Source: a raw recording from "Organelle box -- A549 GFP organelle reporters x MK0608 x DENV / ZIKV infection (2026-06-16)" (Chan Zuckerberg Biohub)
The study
Live A549 human lung adenocarcinoma cells, each well carrying one GFP organelle marker and one mCherry virus reporter, are imaged with or without dengue or Zika virus, and with MK-0608 (an inhibitor of viral genome replication) or its solvent DMSO.

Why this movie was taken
It is one of 16 fields of Zika virus plus 30 uM MK-0608; companion movies show Zika with DMSO and uninfected cells with either. Fields of a well may overlap and are not independent replicates. Top left: GFP-SEC61B (endoplasmic reticulum), maximum projection that may miss part of the cells' depth. Top right: label-free phase, one plane. Bottom left: mCherry pAL17, a Zika translocation sensor; from general knowledge, such sensors are anchored in the endoplasmic reticulum and move to the nucleus when cut by viral protease. Bottom right: merge, GFP green, mCherry magenta. Spinning-disk confocal, 0.353 µm per pixel; 4 frames, at 0, 6, 12 and 18 h after the first, which came a few hours after virus addition (exact delay and dose not given). Cells may move, divide or detach unseen between frames. Fixed contrast, gamma 0.7, bright parts may saturate; bleaching, drift and focus uncorrected.

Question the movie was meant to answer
In Zika-exposed cells given MK-0608, do the sensor's location, the endoplasmic reticulum marker or the cells change over 18 h, and if so how, compared with the other conditions?

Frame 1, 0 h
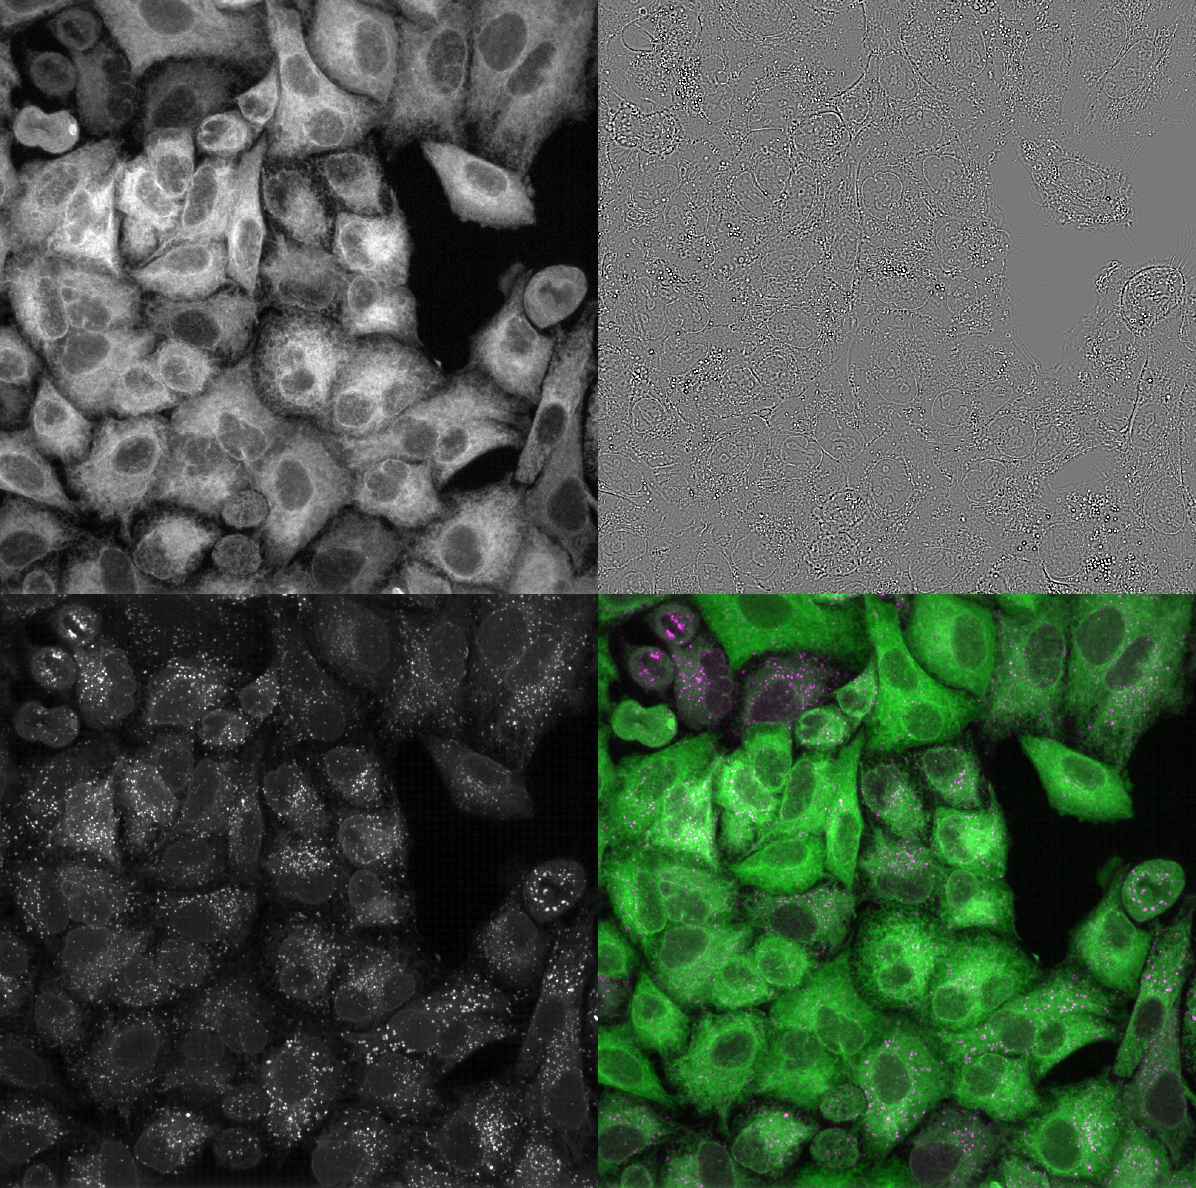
These A549 lung cancer cells are a largely confluent epithelial sheet with a cell-free gap, and their endoplasmic reticulum is the organelle Zika would take over. SEC61B, part of the channel that feeds new proteins into this membrane, marks a network densest around the nucleus, continuous with the nuclear envelope and thinning into a lacy periphery. From other work, Zika RNA is translated here into a polyprotein cut partly by the viral NS2B-NS3 protease, and replication follows in pockets of the same membrane. MK-0608, a nucleoside analogue, blocks the viral polymerase, so incoming genomes could still be translated but not amplified. Too little protease should then be made to free the sensor's mCherry into nuclei.

At this start most cells show no sign of cleavage: their nuclei are darker than or similar to the cytoplasm in the sensor channel, which shows faint cytoplasmic and nuclear-rim signal plus many puncta. The puncta are probably lysosomal, since mCherry resists acid and degradation, or sensor aggregates; they are not evidence of infection. SEC61B and sensor levels vary between cells, probably reflecting uneven expression. A few cells are rounded, one of them two-lobed and possibly dividing. Early infection, drug-blocked infection and no infection would all look like this.

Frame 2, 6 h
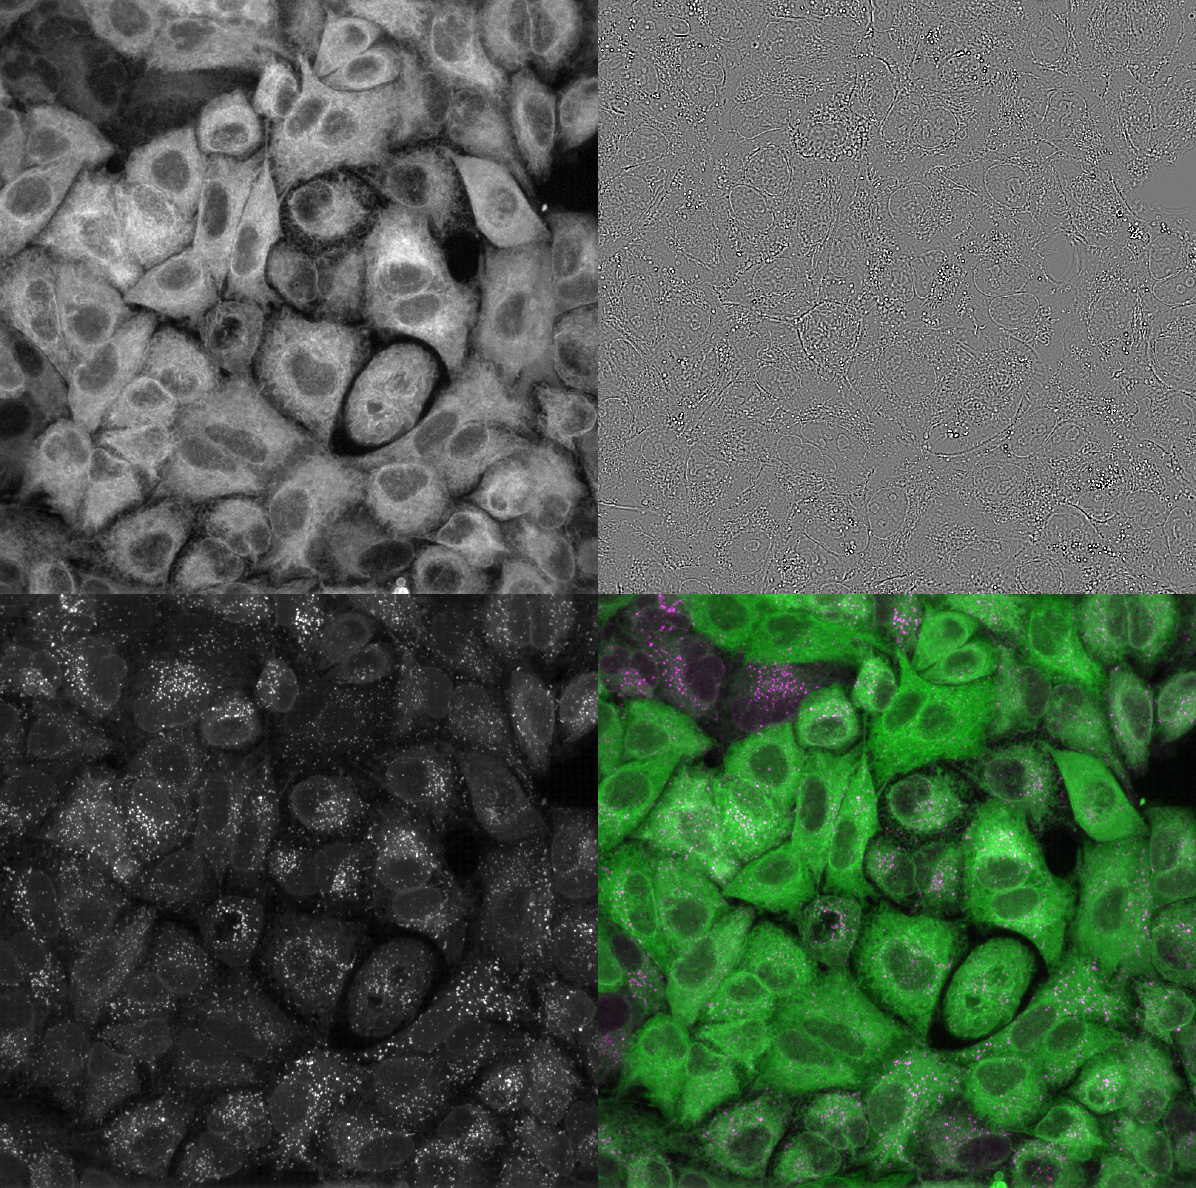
The epithelial sheet has closed most of its cell-free gap, leaving a small hole and an opening at the edge. Cells beside the gap have moved or spread into the space, probably by lamellipodial crawling with some help from division. Where the two-lobed cell lay, two flattened cells with similar SEC61B levels now sit side by side. They are plausibly its daughters, which would favour division over death, but the 6 h gap hides the event. One large oval cell has pulled away from its neighbours. Its endoplasmic reticulum fills the body without a clear nuclear outline, so it may be rounding for mitosis or detaching.

The sensor shows no convincing move into nuclei: most remain darker than or similar to the cytoplasm, and the puncta persist around them. SEC61B still forms nuclear rims and a reticular network, without obvious viral remodelling. This fits a replication block by MK-0608, but also no infection or too little time for protease to accumulate.

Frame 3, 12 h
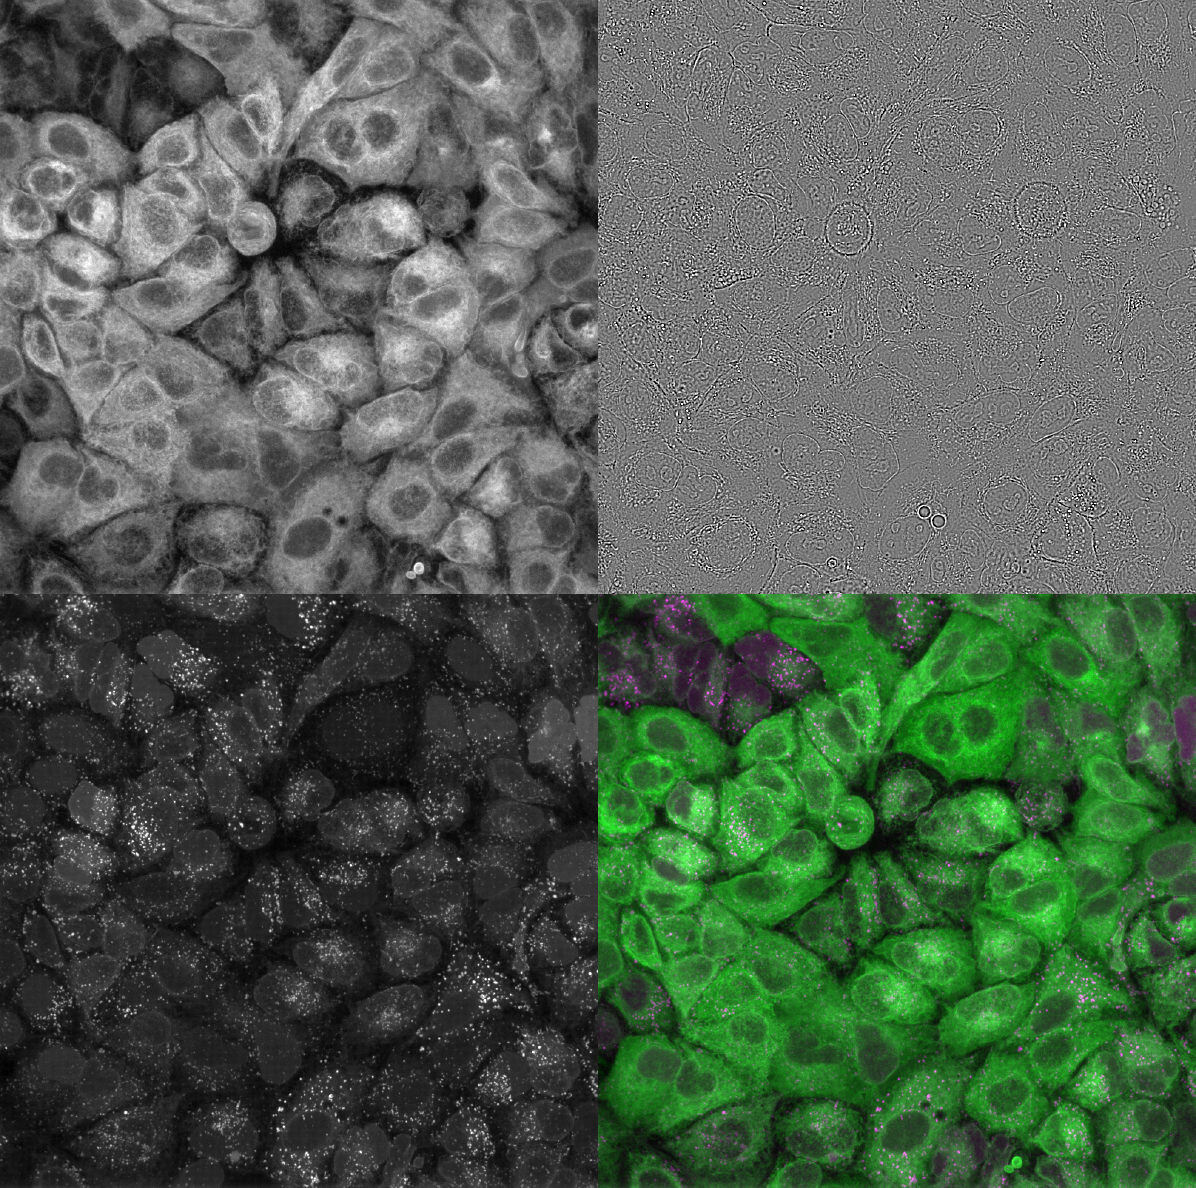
A subset of cells now appears to be cutting the sensor. In the low-SEC61B group near one corner of the sheet, at the opposite edge and in scattered cells elsewhere, nuclei carry diffuse mCherry brighter than their cytoplasm, brightest in a few cells at the opposite edge. SEC61B stays low over many of them, so overlying endoplasmic reticulum is an unlikely source. This suggests viral protease has accumulated in these cells despite MK-0608. The block may be partial, or incoming genomes may supply some protease. Most other nuclei remain dark, and puncta persist. In the two Zika fields examined without the drug, about half of the measurable nuclei have already brightened this clearly by the same time, and almost none in two uninfected fields, so cleavage here is limited rather than absent.

Only a few cells, mainly neighbours near the opposite edge, have gathered SEC61B into a small compact mass beside the nucleus, and those nuclei are also bright. This could be the start of replication membranes. Elsewhere the endoplasmic reticulum is merely thicker on one side of the nucleus, as it was in some cells at 0 h and as it is in uninfected cells.

The sheet has filled its edge opening and small hole. Two cells are newly rounded. One holds its endoplasmic reticulum away from a central bar, as expected when chromosomes line up at metaphase; the other has no clear nuclear outline and may also be in mitosis. The earlier oval cell's fate is unclear.

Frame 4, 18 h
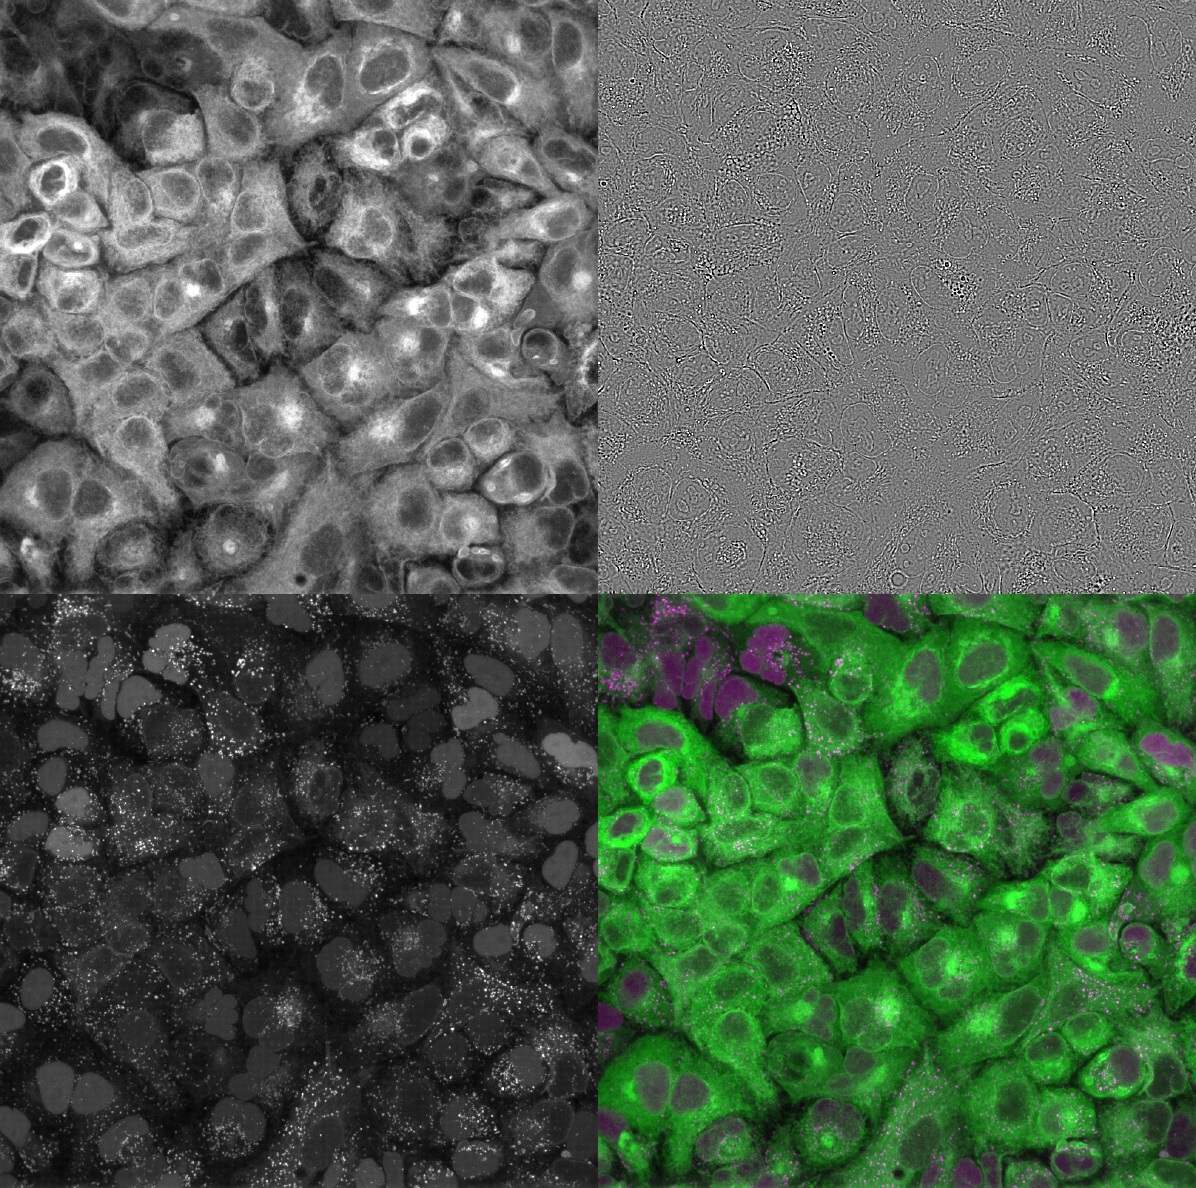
Zika protease activity now appears widespread, so MK-0608 has not kept infection silent in this field. Nearly half of the measurable nuclei carry diffuse mCherry clearly brighter than their cytoplasm, and the low-SEC61B corner group has brightened further, as expected if cleaved sensor keeps accumulating. Spread to new cells or delayed amplification in cells infected at the start could both explain the rise. Some neighbours still have dark nuclei; they may be uninfected, slower or weak sensor expressors. Two fields of Zika without the drug reach a similar share about 6 h sooner, which fits a delay by MK-0608. Nuclei in the two uninfected fields stay darker than or similar to their cytoplasm, so leakage caused by time, crowding or the drug is unlikely.

The endoplasmic reticulum is reorganizing too. In many cells SEC61B has condensed into a compact mass beside the nucleus. Many of these cells are still spread, and the equally crowded uninfected cells keep a diffuse network, which weakens rounding or crowding as the cause and favours viral replication membranes. In Zika-infected HeLa cells, similar large perinuclear clusters hold viral replication proteins and double-stranded RNA (PMC10754076). Several nuclei bend or lobe around the masses, but lobed nuclei also occur in uninfected cells, so nuclear shape alone is not a sign of infection. Some masses lie beside nuclei with little mCherry, so the two signs do not always coincide.

The sheet remains confluent, without mass death. Where the metaphase-like cell lay at 12 h, two flattened cells now sit side by side with dark nuclei, plausibly its daughters, though the 6 h gap hides the event.

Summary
Zika translates its genome on the endoplasmic reticulum; from other work, its protease cuts the polyprotein there and replication membranes form from the same organelle. The sensor reports that protease by releasing mCherry into nuclei, and MK-0608 should limit it by stopping genome amplification.

At 0 and 6 h, the A549 cells showed no convincing cleavage: nuclei were darker than or similar to the cytoplasm, and SEC61B marked an ordinary reticular network. The sheet meanwhile closed most of its gap, filling the rest by 12 h, with some cells in mitosis. By 12 h, a subset of nuclei had gained diffuse mCherry and a few cells had a compact SEC61B mass. By 18 h, both changes were widespread: nearly half of the measurable nuclei were clearly brighter than their cytoplasm, and many cells had a compact perinuclear SEC61B mass. The simplest reading is that infection advanced despite the drug, but late. Some cells kept dark nuclei, and the sheet stayed confluent without mass death.

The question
The sensor and endoplasmic reticulum both change in this field: nuclear mCherry is unconvincing at 0 and 6 h, present in a subset at 12 h and common at 18 h, when SEC61B masses are also most frequent. The cells fill the gap and crowd together.

The companions give a provisional comparison. In two Zika fields without the drug, roughly one measurable nucleus in ten was already bright at 6 h and about half at 12 h, and SEC61B masses were abundant by 12 h and larger than here. This field and a second one from the same drug-treated well had only about one bright nucleus in twenty to one in eight at 12 h, then about four in ten at 18 h. Two uninfected fields, one with MK-0608 and one with DMSO, showed almost no bright nuclei and no comparable masses at any time, even when crowded. The changes therefore depend on Zika, and MK-0608 appears to delay them by about 6 h rather than prevent them. These shares cover only nuclei that could be outlined, and each condition is one well with fields that may overlap, so the size of the delay and its well-to-well variation remain open.

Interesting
1. Infection breaks through 30 µM MK-0608. In Vero cells, 11 µM of this compound almost completely blocked Zika antigen (PMC4862633). A549 cells may activate the drug less well, or the virus dose may be high. The breakthrough is fairly certain, its cause is not. Measure viral RNA across drug and virus doses, with the drug's active triphosphate measured in both cell types.

2. Bright nuclei appear first in patches: the low-SEC61B corner group and, still brighter at 12 h, cells at the opposite edge. The patches could be sites of local spread, or sister cells that share sensor level or drug handling. Low SEC61B alone does not explain them, since bright nuclei are also common in cells with more marker. Confidence is low. Follow lineages at shorter intervals and stain for viral envelope protein.

3. SEC61B masses and nuclear mCherry do not always coincide at 18 h. Remodelling might precede detectable cleavage, or sensor levels might be limiting. Because such masses are absent from the uninfected fields, most are probably viral. Stain for double-stranded RNA and NS3, and follow single cells at shorter intervals.

4. Several cells at 18 h, some clustered, have intense SEC61B rings around dark, rounded spaces. Most of these spaces carry diffuse mCherry, so they are probably lobes of nuclei wrapped in dense endoplasmic reticulum rather than the vacuoles Zika induces in other cells (PMC6971992). Confidence is moderate because the projection hides depth. Add a DNA dye and collect z-stacks.

